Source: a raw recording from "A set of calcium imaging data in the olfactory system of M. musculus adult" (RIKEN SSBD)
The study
Two-photon GCaMP imaging in living mice of sensory neurons, their axon terminals in the olfactory bulb, and mitral/tufted cells, comparing activity during nasal airflow and during odors at several dilutions.

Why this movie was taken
It is one trial of a concentration series in a tracheotomized mouse that includes octylamine, 'Pna' (probably phenethylamine) and no-odor blanks. Here the odor is octylamine 1:100 (inferred from the file label). The signal is GCaMP3 (brighter when calcium rises) in mitral/tufted cells, inferred to be dendrites in glomeruli; no structure is labelled. Artificial sniffing, one cycle per 0.6 s (inferred). Stimulus times were not recorded; odor onset at about 55 s is inferred from sampled trials of the series. Both panels show the same 509 x 24 µm strip. Top: gray fluorescence, lightly smoothed. Bottom: blurred dF/F against the mean of 48-53 s: black no change, red +30%, yellow +80%, white +150% or more, blue -25%, cyan -50%. 207 frames, 0.106 s apart, each the mean of 3 scans, cover 48.0-69.8 s of a 73 s recording. No motion or bleaching correction, so movement or drift can mimic signal. The trial was not chosen for its content and may be uneventful.

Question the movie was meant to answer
Does fluorescence change along the strip around the odor period or with the sniff cycle, and if so where, when and in which direction?

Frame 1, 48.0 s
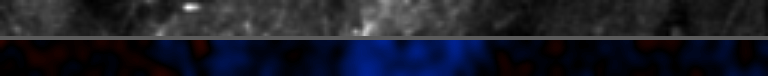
The strip crosses the input layer of the olfactory bulb, where mitral and tufted cells probably spread their apical dendrite tufts inside glomeruli. Each glomerulus gathers axons from sensory neurons that share one odorant receptor. Those axons release glutamate, the tufts depolarize, and calcium enters through NMDA receptors and voltage-gated channels and binds GCaMP3. Periglomerular and granule cell inhibition can push the same cells below their resting activity. In other work, sensory axons of about half of all glomeruli also respond to airflow itself (PMC13116878), so each artificial sniff can drive the bulb without odor. Octylamine, an amine, should excite only glomeruli whose receptors bind it, and may suppress others.

The system is now in its pre-odor period, if the inferred onset near 55 s is right. The resting tissue is uneven: a brighter patch of fine-textured neuropil near the middle of the strip, probably a glomerulus, lies between dimmer regions, and a small, very bright spot off to one side could be a cell body or a process in cross-section. The bright patch sits about 10% below its own 48–53 s mean while its surroundings are within about 3% of theirs. Its dendrites therefore probably fluctuate before odor, and this frame may catch a trough between sniff-driven calcium rises. One frame cannot show a rhythm, and a small tissue shift could also dim it.

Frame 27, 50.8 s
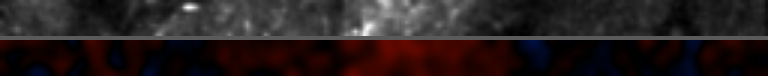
The glomerular patch is already active before odor: its GCaMP3 signal swings about 10% below and 10% above its own mean once every 0.6 s. Highs come at 48.3, 48.9, 49.5, 50.1 and 50.7 s, with a low between each pair, so every artificial sniff gives one rise. This fits calcium entering the dendrites with each sniff, probably because airflow excites the sensory axons converging here. A spontaneous rhythm would be unlikely to hold exactly the sniff period.

The neuropil next to the patch, on the side of the bright spot, follows it at roughly 3–5%, nearly in step. The tissue beyond the dark area swings about as weakly and slightly later, perhaps because its sensory input arrives later. The dim tissue on the patch's other side barely follows, at about 2%, so a change in illumination is unlikely. The fine texture stays in place to within a fraction of a micrometre, which argues against sideways movement, but movement-related focus shifts remain possible. Odor responses must exceed this swing.

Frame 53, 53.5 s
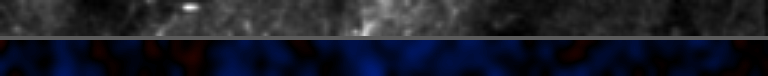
The glomerular patch is still in its resting, fluctuating state, with no sustained response before the inferred odor onset. Its GCaMP3 signal keeps the 0.6 s sniff rhythm, with highs of about 7–10% at 51.3, 51.9, 52.4 and 53.1 s and lows of about 9–11% below its mean between them. At 53.5 s it is about 6% below, just past a low. Dendritic calcium probably rises with airflow-driven glutamate release and clears between sniffs, so each peak returns to a similar level.

At 51.2 s the patch is already slightly elevated while the neuropil beside it and the dim tissue are still about 2–4% low, which favours local activity over a common change. At 53.5 s the dip also reaches its neighbours, but only by 2–3%. A weak shared airflow input could explain that, and broad inhibition or a small focus shift may contribute.

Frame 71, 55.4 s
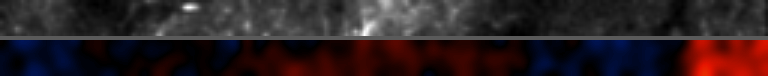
The first odor-like response appears in a new place: the dim neuropil at the far end of the strip, beyond a narrow dark gap on the side away from the bright spot. This territory stays near its mean through 55.2 s, then rises by about 20% on average, and about 35% at its strongest point, within 0.2 s. The timing fits the inferred onset near 55 s. Octylamine has probably reached sensory neurons whose axons converge here, and their glutamate now drives calcium into mitral/tufted dendrites.

The rise stops at the dark gap, and the neuropil just across it is slightly below its mean. That boundary suggests a separate glomerulus with its own receptor input, and argues against an illumination change or whole-strip movement, though one frame cannot show whether the response lasts.

The middle patch is only about 6% up, within its pre-odor range, so it shows no clear odor response yet. Its lows at 54.6 and 55.2 s, about 10% below its mean, are 0.6 s apart, consistent with sniff-driven input.

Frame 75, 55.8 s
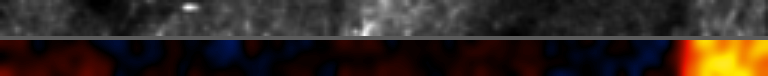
The odor response is now well established in the end glomerulus, whose GCaMP3 signal climbs from about 20% to about 65% above its mean in 0.4 s, and to about 90% at its brightest. The climb is uneven: a quick rise by 55.5 s, a plateau near 50% at 55.6–55.7 s, then another jump at 55.8 s. Successive sniffs probably deliver bursts of glutamate, and because GCaMP3 releases calcium slowly, each new burst adds to the last. Two steps are too few to prove sniff locking, although the plateau falls where the middle patch has its low.

The whole visible territory brightens, more strongly in some parts than others, and fine strands stand out without moving, as expected if many dendritic branches share the same sensory input. The rise still stops at the dark gap. The neuropil across it stays near its mean, so neither excitation nor clear lateral suppression has spread there.

The middle patch dips about 6% at 55.7 s, roughly 0.5–0.6 s after its last low, then recovers. It probably still follows airflow, with a shallower low than before.

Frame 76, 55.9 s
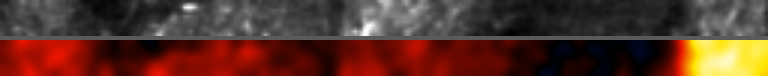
A shared input, arriving with the next sniff, now drives much of the strip at once and exceeds the airflow rhythm. Within 0.1 s, GCaMP3 signal rises from near its mean to about 16% above in the middle glomerular patch, 15% in the neuropil toward the bright spot and 24% in the tissue beyond the dark area. Their pre-odor highs were only about 10, 4 and 6%. The timing matches the expected sniff high, so airflow probably sets the moment, while octylamine or a flow change at odor delivery adds to the drive. In a no-odor trial of the same series, the middle patch also rises above its earlier range at about this time, so its rise cannot be credited to octylamine.

The end glomerulus climbs in the same frame, from about 65% to 100% above its mean. Its dendrites probably receive the same sniff, with odor-activated axons adding far more glutamate.

The dim neuropil between the middle patch and the dark gap stays near its mean. That exception argues against an illumination change and suggests weak input or local inhibition there, although a brief focus shift could contribute to the small rises elsewhere.

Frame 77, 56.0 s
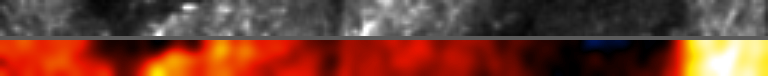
A second odor response probably develops in the neuropil beside the bright spot and in the tissue beyond the dark area, one sniff, about 0.6 s, after the end glomerulus. GCaMP3 signal jumps in 0.1 s from about 15% to 35% above its mean in the neuropil, with strands reaching about 80%, and from about 24% to 37% in the tissue. Before odor both followed the sniff by only about 5%, so airflow alone no longer explains them. Octylamine probably recruits less sensitive or more slowly driven sensory axons here.

The strongest rise follows a strand at the margin of the dark area, where a small tissue shift could exaggerate dF/F, but the increase also spans the broader neuropil.

The middle patch reaches about 23%, more than twice its pre-odor highs of about 10%, so it too is driven beyond airflow. In a no-odor trial of the same series it rises even further at this time, which points to a flow change or trace odor at delivery rather than to octylamine. The dim neuropil beyond it remains near its mean. The end glomerulus averages about 125%, with 150% or more in its core. Recruitment is therefore selective, although the new response must outlast this sniff to be convincing.

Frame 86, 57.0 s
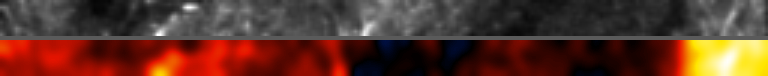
The neuropil beside the bright spot now passes the test set at 56.0 s: its response outlasts one sniff. Its GCaMP3 signal dips to about 25% by 56.5 s, returns to about 40% at 56.7 s, and is near 20% at 57.0 s. The tissue beyond the dark area behaves similarly, ending near 25%. In a no-odor trial of the same series that tissue rises by only a few percent, so its response fits octylamine best, while the neuropil rises there about half as much as here.

The end glomerulus holds a higher plateau, above 100%, with a dip at 56.4 s and a peak near 150% at 56.7 s. Highs about 0.6 s apart and lows at 56.4 and 57.0 s fit the sniff, so each sniff probably renews an odor drive that does not fully decay.

The middle patch falls from about 25% to near its mean. Its lows at 56.4 and 57.0 s stay at about 7 and 1%, instead of 10% below as before odor, so extra drive persists between sniffs. A thin curved process along its border emerges at about 25%, with no sideways shift of the tissue. The dim neuropil rises only about 5–9%, without suppression.

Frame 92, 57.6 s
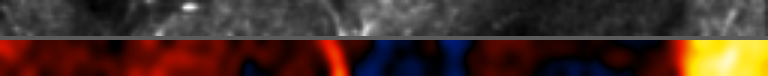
One full sniff cycle passes through the strip, and the two odor responses now separate. In the end glomerulus, GCaMP3 signal climbs to about 140% above its mean by 57.3 s, with 150% or more in its core, and falls only to roughly 100% by 57.6 s. Octylamine-driven axons probably keep releasing glutamate with each sniff, before calcium clears from the dendrites.

The neuropil beside the bright spot also peaks near 57.3 s, at only about 23%, and drops to about 7% by 57.6 s, below its 57.0 s trough. Its odor drive is therefore weaker or fading, perhaps through adaptation or inhibition, and is less sustained than it seemed at 57.0 s.

The middle patch rises to about 20% and then falls to about 3% below its mean. Its peak is still twice its pre-odor highs, but both peak and trough are sinking, so its extra drive is fading too. The thin curved process along its border climbs steadily from about 25 to 40% through this swing. It may be a dendrite or other process with its own slow calcium rise, since the surrounding texture does not shift sideways, but a small focus shift could also sharpen it.

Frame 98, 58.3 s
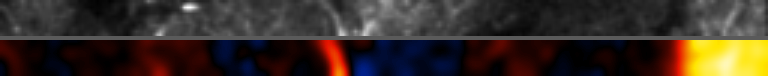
The two odor responses now part clearly: the end glomerulus stays strongly driven, while the neuropil beside the bright spot has returned to rest. With the next sniff, the end glomerulus rises from about 100% to over 130% above its mean, around 150% in its core, by 57.8–57.9 s, then falls back to roughly 95%. Octylamine-driven axons probably still renew glutamate release each cycle, holding dendritic calcium high between sniffs.

The neuropil beside the bright spot reaches only about 10% on this sniff and ends at its mean. The sniff still arrives, since the middle patch swings from about 3% below its mean to 16% above and back to 5% below on the same 0.6 s schedule. Adaptation of weakly activated sensory axons, or local inhibition, could explain the loss.

The thin curved process peaks near 48% at 57.7–58.1 s and barely follows the sniff. The same process also brightens over the odor period in phenethylamine trials of this series, so a slow, sustained calcium rise is more likely than a chance tissue shift, though a focus change is not excluded.

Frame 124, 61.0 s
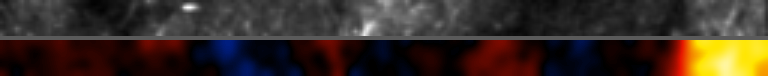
The end glomerulus is still driven by odor about 6 s after the inferred onset, but its response is weakening with each sniff. Its peaks fall steadily from about 130% above its mean at 58.5 s to 121, 114, 109 and 103% by 60.9 s, and its lows from about 95% at 58.3 s to 72% at 60.6 s. Octylamine-driven axons still renew dendritic calcium, perhaps releasing less glutamate as receptors adapt or presynaptic inhibition builds.

The middle patch has settled back to its airflow range, swinging from about 10% above its mean at 59.6 s to about 8–9% below at 60.0 and 60.6 s. The neuropil beside the bright spot stays at or a few percent below its mean, so its odor response has not returned.

The thin curved process fades smoothly from about 42% to 10%. A slow calcium rise in that process that now clears would explain this, although focus could also have drifted back.

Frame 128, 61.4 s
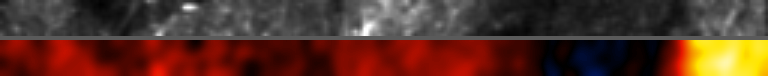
The bulb runs through one more sniff, and nearly the whole strip takes part more strongly than on the sniffs before it. The end glomerulus falls to about 62% above its mean by 61.2 s and recovers to about 90% by 61.4 s. That trough, six cycles after the one near 100% at 57.6 s, supports the view that its octylamine response is weakening while each sniff still renews dendritic calcium.

The middle patch dips about 8% below its mean and returns to about 18% above, well over its recent highs of 8–11%. The tissue beyond the dark area reaches about 16% and the neuropil near the bright spot about 10%, both above their pre-odor swings. Airflow at its usual strength therefore does not explain this rise. A change in flow or odor at the end of delivery is a plausible cause, as is a brief return of excitation.

The dim neuropil before the dark gap stays at its mean or just below, so the rise is not strip-wide illumination, though a focus shift could contribute.

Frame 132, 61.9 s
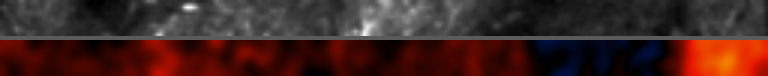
The tissue is in the falling phase of a sniff, as glutamate release pauses and calcium clears from the dendrites. The end glomerulus falls fastest, from about 90% above its mean at 61.4 s to about 40% at 61.9 s. That is already below the trough near 62% at 61.2 s, so its octylamine drive is dropping sharply. Receptor adaptation, presynaptic inhibition or odor ending could all cause this; the odor's end was not recorded.

The middle patch drops from about 18% to 2% by 61.8 s, a higher low than the 8–9% below its mean on recent sniffs. The tissue beyond the dark area peaks at 61.5 s, near 23%, and the neuropil beside the bright spot near 15%; both are still about 8–9% up at 61.9 s. All three therefore keep more calcium through this trough than on the preceding sniffs, consistent with added excitation around the end of the odor.

The dim neuropil before the dark gap stays at or just below its mean without following the sniff. Weak inhibition is possible, but so is slow bleaching or focus drift.

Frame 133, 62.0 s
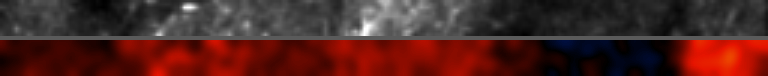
The next sniff arrives on schedule, 0.6 s after the rise at 61.4 s, but this time the end glomerulus does not rise with it. Within 0.1 s, GCaMP3 signal in the middle patch climbs from about 6% to 18% above its mean, and the neuropil beside the bright spot from about 9% to 14%. Both exceed their pre-odor highs, so this sniff, like the last, still carries more than the usual airflow drive. The end glomerulus instead slips from about 40% to 30%. On earlier shared rises it climbed, so its octylamine drive has probably collapsed, leaving mainly slow calcium clearance. Odor ending would explain this well, as would receptor adaptation, but a rise delayed by one frame is still possible.

The neuropil beside the bright spot rises together with the middle patch, while the tissue beyond the dark area has yet to rise. The dim neuropil before the dark gap stays near its mean, which argues against a strip-wide illumination change.

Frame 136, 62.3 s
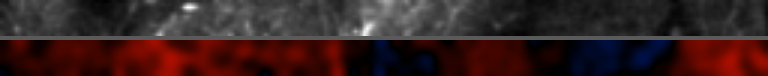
The end glomerulus has probably lost its odor drive: the delayed rise left open at 62.0 s does not come. Its GCaMP3 signal slides on through the sniff, from about 29% to 24% at 62.1 s and 15% at 62.3 s. Since the peak near 90% at 61.4 s it has halved about every 0.3 s, as expected if glutamate release has dropped and calcium is leaving both the dendrites and the slow indicator; GCaMP3 signals in beating heart cells decay over roughly 0.2 s (PMC4630588). Such an abrupt change suits odor ending better than gradual receptor adaptation, though its timing was not recorded.

Sniff input continues elsewhere. The middle patch holds near 18% until 62.1 s, then falls to its mean by 62.3 s, on the sniff schedule. The neuropil beside the bright spot peaks at about 18% at 62.1 s, well above its pre-odor swing, and halves to about 9% by 62.3 s. This second raised sniff fits a short excitation around the end of the odor, although the cause is not visible. The dim neuropil stays slightly below its mean.

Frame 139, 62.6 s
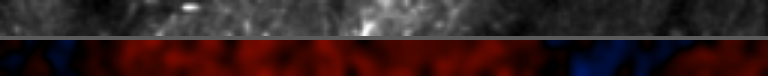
The airflow rhythm continues while the end glomerulus misses a second sniff, which strengthens the case that its octylamine drive has gone. The middle patch dips about 6% below its mean at 62.4 s, recovers by 62.5 s and reaches about 9% above by 62.6 s, back to the size of its pre-odor highs. Over the same interval, GCaMP3 signal in the end glomerulus only slides from about 15% to 7%, as expected while residual calcium clears. Before odor this territory followed the sniff by only about 1%, so airflow alone probably drives its sensory axons little.

The neuropil beside the bright spot dips to about 5% and returns to about 10% as the sniff arrives. The tissue beyond the dark area falls to its mean and has not yet risen, which fits the slightly later swing it showed before odor.

The dim neuropil before the dark gap remains slightly below its mean, with no rebound now that the neighbouring odor response has nearly ended. Inhibition tied to that response therefore looks less likely than slow bleaching or drift.

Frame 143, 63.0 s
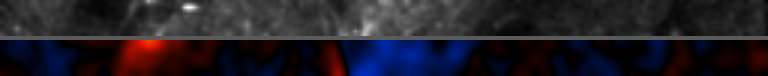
The sniff drive subsides, and the middle patch falls into its next trough on schedule. Its GCaMP3 signal holds about 9% above its mean until 62.7 s, nears the mean at 62.8 s and is about 10% below by 63.0 s, 0.6 s after the 62.4 s low. Calcium probably clears from the dendrites as airflow-driven glutamate release pauses.

A bright process at the margin of the dark area, cut by the strip's edge, goes the other way and climbs from about 20% to 40%. It is not the strand that rose at 56.0 s, which lies at the opposite edge of the strip and is now close to rest. The thin curved process along the patch's border stays about 10–15% up, while the neuropil between returns to its mean. A small tissue shift could both brighten the edge process and deepen the trough, though local calcium entry in that process is possible.

The end glomerulus drifts from about 7% to its mean without a sniff rise, so its octylamine response is essentially over. The tissue beyond the dark area barely rises at 62.7 s before falling slightly below its mean.

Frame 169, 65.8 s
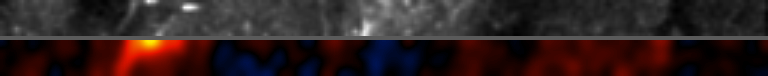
Slow changes now run on top of the sniff rhythm, and none looks like a renewed octylamine response in the end glomerulus, which stays near its mean.

The bright process cut by the strip's edge climbs from about 40% to 85% at its core. The tissue has also crept sideways by roughly 0.4 µm, so slow drift bringing the process into view is likely. Calcium may still contribute: the same process brightens during phenethylamine in other trials of this series.

The middle patch keeps its 0.6 s rhythm on a lower baseline. Its lows reach about 16% below its mean at 64.2 s and about 13–14% at 64.8 and 65.4 s, and its highs sink to within a few percent of its mean. A no-odor trial shows a similar lowering after the same period, so octylamine-driven inhibition is not needed; reduced airflow drive, a rebound after raised activity, bleaching or drift could each contribute.

The dim neuropil before the dark gap rises slightly, to about 8% at 65.8 s, stopping at the gap. Release from inhibition is possible, but so is drift.

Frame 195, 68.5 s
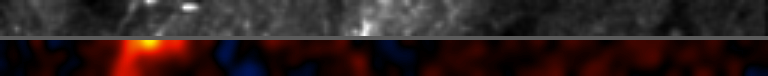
The bulb stays in its post-odor state, with no new octylamine response: the end glomerulus remains within a few percent of its mean. Airflow input to the middle patch probably continues on every sniff. Its highs reach about 4–5%, at 66.2, 66.8, 67.4 and 68.0 s, about half their pre-odor height, and its lows about 10–13% below its mean, as at 67.2 s. A lower baseline or weaker input remains plausible.

The bright process at the strip's edge climbs further, to about 110% at its core at 67.2 s, and slips back to about 80–95% by 68.5 s. On top of this it brightens slightly whenever the patch is low. That opposite rhythm is hard to explain by shared sniff excitation and suggests small sniff-linked movement or focus change on top of slow drift, though inhibition or sustained calcium in the process is not excluded.

The dim neuropil before the gap repeatedly sits about 4–10% up, including while the patch is lowest, so its 65.8 s rise was not a single-frame event. Release from inhibition is possible, but a slow focus change is at least as likely.

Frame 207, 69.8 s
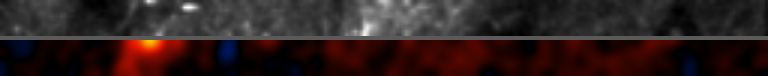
The airflow rhythm outlasts the odor response: the middle patch drops about 11–13% below its mean at 69.0 and again at 69.6 s, one 0.6 s sniff apart and in step with its 67.2 s low. By 69.8 s it is about 6% above, probably as the next sniff renews glutamate release onto its dendrites. Its lows are only slightly deeper than those before odor, while its peaks reach about 5–6% instead of 10%, so weaker sniff input or drift fits at least as well as a lower baseline. Such fast drops may still include small movement.

The neuropil toward the bright spot dips only 2–4% with the patch, while the dim neuropil before the gap stays about 3–8% up even at 69.6 s, so it shares little of this rhythm. The bright process at the strip's edge eases to about 70–90% at its core, still brightest when the patch is low, which is best explained by drift and small movement.

The end glomerulus stays near its mean. It gave the trial's clearest probable octylamine response: strong, local and reversible.

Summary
Mitral and tufted cell dendrites probably receive sensory glutamate within glomeruli, and GCaMP3 reports the resulting calcium. Before odor (48.0–55.2 s), the middle patch swings about 10% either side of its mean, consistent with airflow exciting its axons on each 0.6 s sniff. From 55.3 s the end glomerulus, bounded by a dark gap, responds strongly: about 65% above its mean at 55.8 s and 150% in its core by 56.0 s. Its calcium then rises and falls with the sniff on a high plateau, probably because octylamine-driven axons renew glutamate release before calcium clears. Its peaks shrink from about 147% at 56.7 s to 103% at 60.9 s. After 61.4 s the signal halves about every 0.3 s without rising on the next sniffs, reaching 15% at 62.3 s and its mean by 63.0 s, probably because odor ended. One sniff after the end glomerulus, from 55.9 s, the tissue beyond the dark area and the neuropil beside the bright spot rise to about 40% for roughly three sniffs, and the middle patch to about 25%. These three rise briefly again at 61.4–62.1 s. The patch keeps its rhythm to 69.8 s.

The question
The movie answers largely yes. Fluorescence clearly rises around the inferred odor period in the end glomerulus: near its mean at 48.0 s, about 100% up at 55.9 s, 90% at 61.0 s, 15% at 62.3 s and back near its mean at 69.8 s. A no-odor trial of the same series lacks this response, which supports odor as its cause. The brief rise beyond the dark area is also nearly absent there, about 4% against 29% here, so it is probably odor too. The neuropil beside the bright spot rises in both, about twice as much here. The middle patch rises in both, and less here (about 14% against 24% over the first two sniffs), so its rise is not evidence for octylamine. The patch goes up and down every 0.6 s before, during and after odor (lows at 54.6, 55.2, 69.0 and 69.6 s). Without recorded sniff or valve times, sniff locking and exact odor latency remain inferred, and one octylamine trial against one blank cannot prove specificity.

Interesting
First, airflow and odor sensitivity seem to separate: the middle patch follows sniffs strongly without a clear octylamine response, while the end glomerulus follows them by only about 1% before odor. In other work about half of glomeruli respond to airflow, with amplitudes that differ between them (PMC13116878). Moderately sure: the tissue shows almost no sideways movement with the sniff, but focus shifts could contribute. Varying flow rate in blanks, with a calcium-insensitive marker, would test this.

Second, the tissue beyond the dark area and the neuropil beside the bright spot respond for about three sniffs, starting one sniff late, while the end glomerulus stays driven for about 6 s. Adaptation of weakly activated axons or local inhibition could explain this. Fairly unsure; repeated trials, other dilutions and imaging of the axon terminals would separate the two.

Third, the middle patch rises less with octylamine than in the no-odor trial. Octylamine might partly suppress it through lateral inhibition, or the blank might carry trace odor or a flow change, since this patch responds strongly to dilute phenethylamine in other trials. Low confidence; interleaved, repeated blanks and octylamine trials, then local block of GABA receptors, would decide. The slow 5–10% rise of the dim neuropil after 65.8 s and the brightening process at the strip's edge accompany a sideways drift of about 0.5 µm, so drift is their likeliest cause.

